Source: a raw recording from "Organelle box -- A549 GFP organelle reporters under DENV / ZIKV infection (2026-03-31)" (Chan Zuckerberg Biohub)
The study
Live A549 human lung adenocarcinoma cells, each well carrying one GFP-tagged organelle marker, were imaged in 3D every 6 h on a spinning-disk confocal under four conditions: two uninfected wells, one with Dengue virus and one with Zika virus. The collection allows organelles and cell shape to be compared with and without infection.

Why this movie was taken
It is one field of uninfected control well B1, a reference for the infected wells; it was not chosen for any particular event. Left panel: GFP-tagged SEC61B, a marker for endoplasmic reticulum, as the archive's maximum projection, which may not span the cells' whole depth. Right panel: label-free phase of the same field, one plane, reconstructed from brightfield. Scale 0.352 µm per pixel. There are only 4 frames, at 0, 6, 12 and 18 h after the first frame, so cells can move, divide or detach unseen between them. Fluorescence is reduced in size and shown with gamma 0.7 at fixed contrast; the brightest parts can saturate. Bleaching, drift and focus are not corrected. Fields of one well may overlap and are not independent replicates.

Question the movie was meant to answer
Without virus, what do the SEC61B signal and the cells' shape, number and arrangement look like over 18 h, and do they change?

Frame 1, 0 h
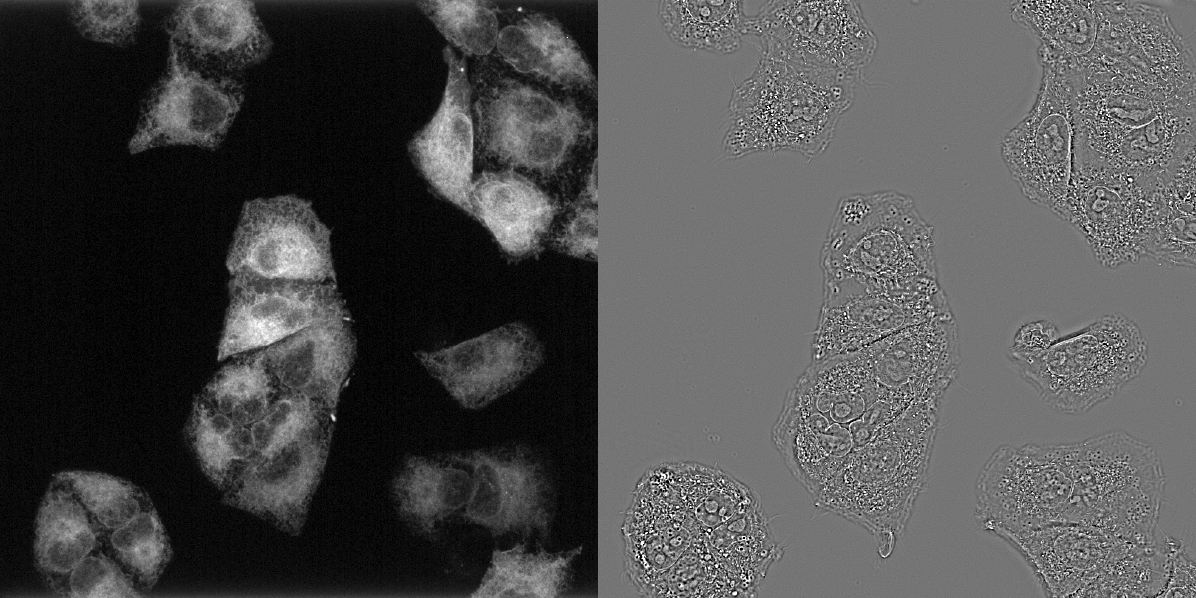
These are A549 lung adenocarcinoma cells, epithelial cells that grow attached and form islands. Their endoplasmic reticulum (ER) is marked through SEC61B, a small membrane-anchored subunit of the Sec61 channel, through which new secretory and membrane proteins enter the ER. The ER is one continuous membrane system: the nuclear envelope, dense stacked sheets around it, and a tubular network reaching the cell edge. Dengue and Zika viruses are known to remodel this membrane into replication compartments (PMC10754076), so this uninfected well asks how much ER and cell shape vary without virus.

At the start the cells are spread in islands that cover about half the field, leaving space to migrate or divide into. SEC61B is densest beside the nuclei, rims them as nuclear envelope, and thins to a lacy network at the margins, as in the top cell of the central column; nuclear interiors are dim. Neighbours differ in brightness, probably through reporter level and cell thickness; one lower-right cell, plain in phase, has almost no SEC61B signal and probably barely expresses the reporter. Lower in the central column, phase resolves the crowded SEC61B-rimmed compartments as about three small, lobed nuclei pressed together, each backed by its own mass of ER, so these are probably three neighbouring cells. A broad cell in the right-hand island holds two nuclei within one ER mass and is probably binucleate. A crumpled round body at the lone cell's margin has almost no SEC61B; it may be a membrane ruffle or bleb, or a dying cell's remnant. No clearly mitotic cell is visible.

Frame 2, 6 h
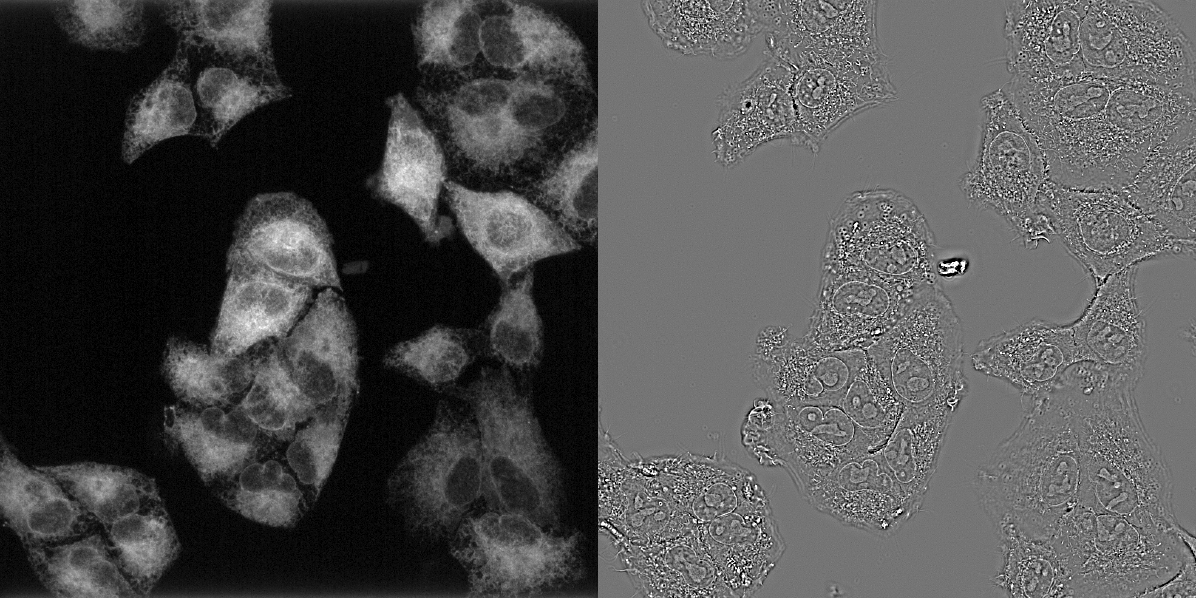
Over six hours the uninfected cells probably divided and certainly migrated, while their ER kept its basic layout. Where the lone cell sat, two smaller, similarly dim cells lie joined by thin cytoplasm, and the lower cell of the upper-left group has likewise given way to two side by side. Daughter pairs are the simplest reading, though mitosis fell unseen between frames and neighbours could have moved in. At the right-hand island's edge, the elongated bright cell has moved outward, and the rounded one has stretched into a diamond touching one of the new cells, so gaps are closing by spreading as well as by added cells.

SEC61B still rims the nuclei and fades to a network at the margins, reshaping with each cell. In the central island the crowded cells have moved apart enough to show one nucleus each, but several of these nuclei are deeply notched: two- and three-lobed outlines appear in both SEC61B and phase. Crowding could fold them, as could an earlier faulty division. The round body beside the lone cell has gone, while similar crumpled structures now sit on the margins of the central island and the elongated bright cell, which favours active membrane ruffling or blebbing. A refractile fragment beside the central island may be cell debris.

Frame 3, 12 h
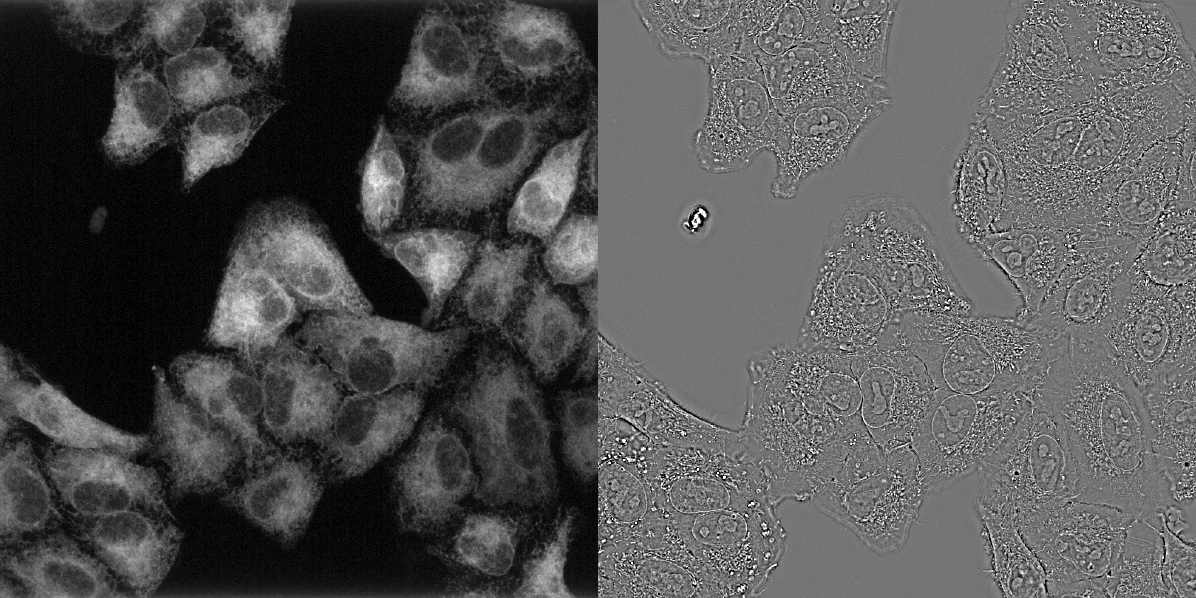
The uninfected cells are joining into a more continuous sheet. The compact central island has flattened and fanned out. One of its cells now extends to the right-hand island, leaving a narrow cleft above it, while an elongated cell from the lower-left group reaches the island's other side. Crawling and spreading, probably driven by actin-rich margins, would explain this. The upper-left group has gained cells, by division or by arrival from outside the field, but no mitosis is caught.

SEC61B keeps its perinuclear density, nuclear rims and lacy periphery as cells change shape. In the triangular cell at the cleft the nucleus is clearly lobed in both SEC61B and phase. In the narrow bright cell above it, SEC61B lines seem to divide the nucleus, yet phase shows a smooth single oval, so there the lines are probably a fold of nuclear envelope or ER lying over the nucleus. In the right-hand island, a broad cell still holds two nuclei in apparently shared cytoplasm and is probably binucleate. The two small, dim cells have probably moved deeper into that island, though their identities are uncertain. The fragment beside the central island is gone; a similar one in open space may be the same drifting debris.

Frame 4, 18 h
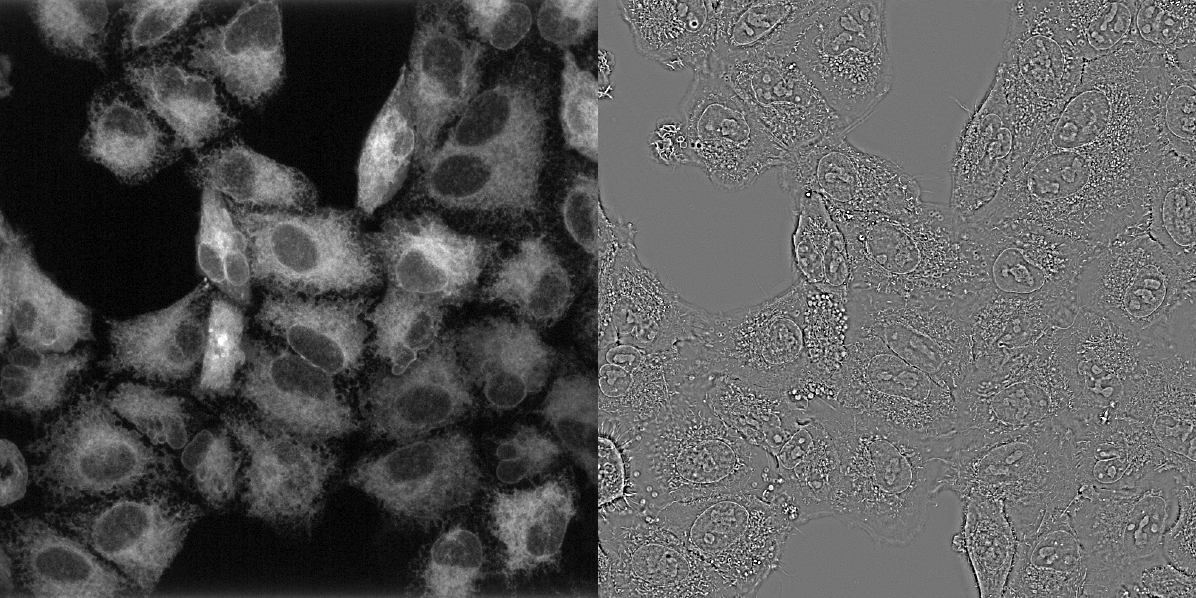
The uninfected cells have knitted the islands closer together: a cell now bridges the upper-left group and the central island, probably by crawling and spreading, and cells cover over 80% of the field, although open spaces remain.

The clearest new event is at the left edge, where one cell is probably in mitosis. It has rounded to about 23 µm, phase shows spiky retraction fibres around it, and SEC61B fills its outer zone but leaves a dark centre with no nuclear rim. In other human cells, dividing cells likewise pack ER around a membrane-free spindle zone (PMC9066052).

At the junction, the two broad bright cells of 12 h are no longer recognisable. A narrow bright cell there shows two small nuclei side by side in phase as well as SEC61B, one of them constricted; it may be binucleate, or two recent daughters still pressed together. Below it, a compact cell has bright SEC61B clumps, no clear nucleus and bead-like refractile granules. It is probably stressed or dying, with compaction concentrating its ER, though its origin is unseen. Several spread cells elsewhere also have lobed nuclei, and one carries a string of small SEC61B-rimmed compartments, perhaps micronuclei or nuclear buds.

Otherwise SEC61B still forms nuclear rims and lacy margins, and the probable binucleate cell persists. Across 18 h, this control thus varies greatly in cell shape and arrangement while most cells keep their ER layout; lobed nuclei or isolated ER clumping would not by themselves indicate infection.

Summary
These uninfected A549 cells grow as attached islands whose ER is one membrane system: nuclear envelope, dense perinuclear membrane and a peripheral network. SEC61B, part of the Sec61 protein-entry channel, marks all three. At 0 h the islands were separate and covered about half the field. By 6 h two cells lay where a lone one had been, and another pair had appeared in the upper-left group. Division probably produced both pairs, though neither division was seen. By 12 h the central island had flattened and met its neighbours, and by 18 h a bridging cell linked it to the upper-left group. Crawling and spreading probably drove this, and over 80% of the field was covered while gaps remained. In most cells the ER followed the changing outline, keeping nuclear rims, perinuclear density and lacy margins. Since ER tubules rearrange continually in other cells (PMC8355327), this stable layout is probably actively maintained. At 18 h there were two clear exceptions: a rounded cell at the left edge, probably in mitosis, whose ER surrounded a dark centre without a nuclear rim, and a compact cell with clumped SEC61B.

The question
The movie answers partly. Without virus, SEC61B organisation is largely stable at all four times, whereas cell shape and arrangement change greatly. Visible cells rise from roughly 25 at 0 h to about 40 at 18 h, an approximate count that includes cells cut by the field edge. Division probably contributes, and the mitotic-looking cell shows that cells probably still cycle, but arrivals from outside cannot be excluded. Brightness differs between neighbours throughout, and at least one cell at 0 h has almost no SEC61B signal, so reporter level varies between cells. A trend in SEC61B amount cannot be judged, because cell thickness, focus and bleaching also affect signal. Lobed nuclei occur at every time, so they belong to this uninfected culture. Six-hour gaps hide lineages, most mitoses and deaths, and this single field, without an infected comparison, cannot define the normal range or show virus effects.

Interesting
1. A broad cell in the right-hand island holds two nuclei at all four times. It may be binucleate after failed cytokinesis; I am fairly confident, though a faint boundary could be missed. A membrane marker, DNA label and imaging every few minutes would test this.

2. Nuclei are often notched or lobed, from the crowded central island at 0 h to spread cells at 18 h, when one cell also carries a string of small SEC61B-rimmed compartments and a narrow bright cell shows two small nuclei. Squeezing or chromosome missegregation could explain the lobes and small compartments; the paired nuclei could be one binucleate cell or two recent daughters. Confidence is high for lobing, which SEC61B and phase both show, and low for micronuclei or binucleation there. DNA and lamin staining in full 3D stacks would separate these.

3. The compact cell at 18 h has bright SEC61B clumps, bead-like granules and no clear nucleus. It may be dying or being squeezed out by neighbours, or simply thick; confidence is low to moderate. Caspase and membrane-integrity dyes with faster 3D imaging would tell, and counting such cells across wells would give the uninfected baseline.

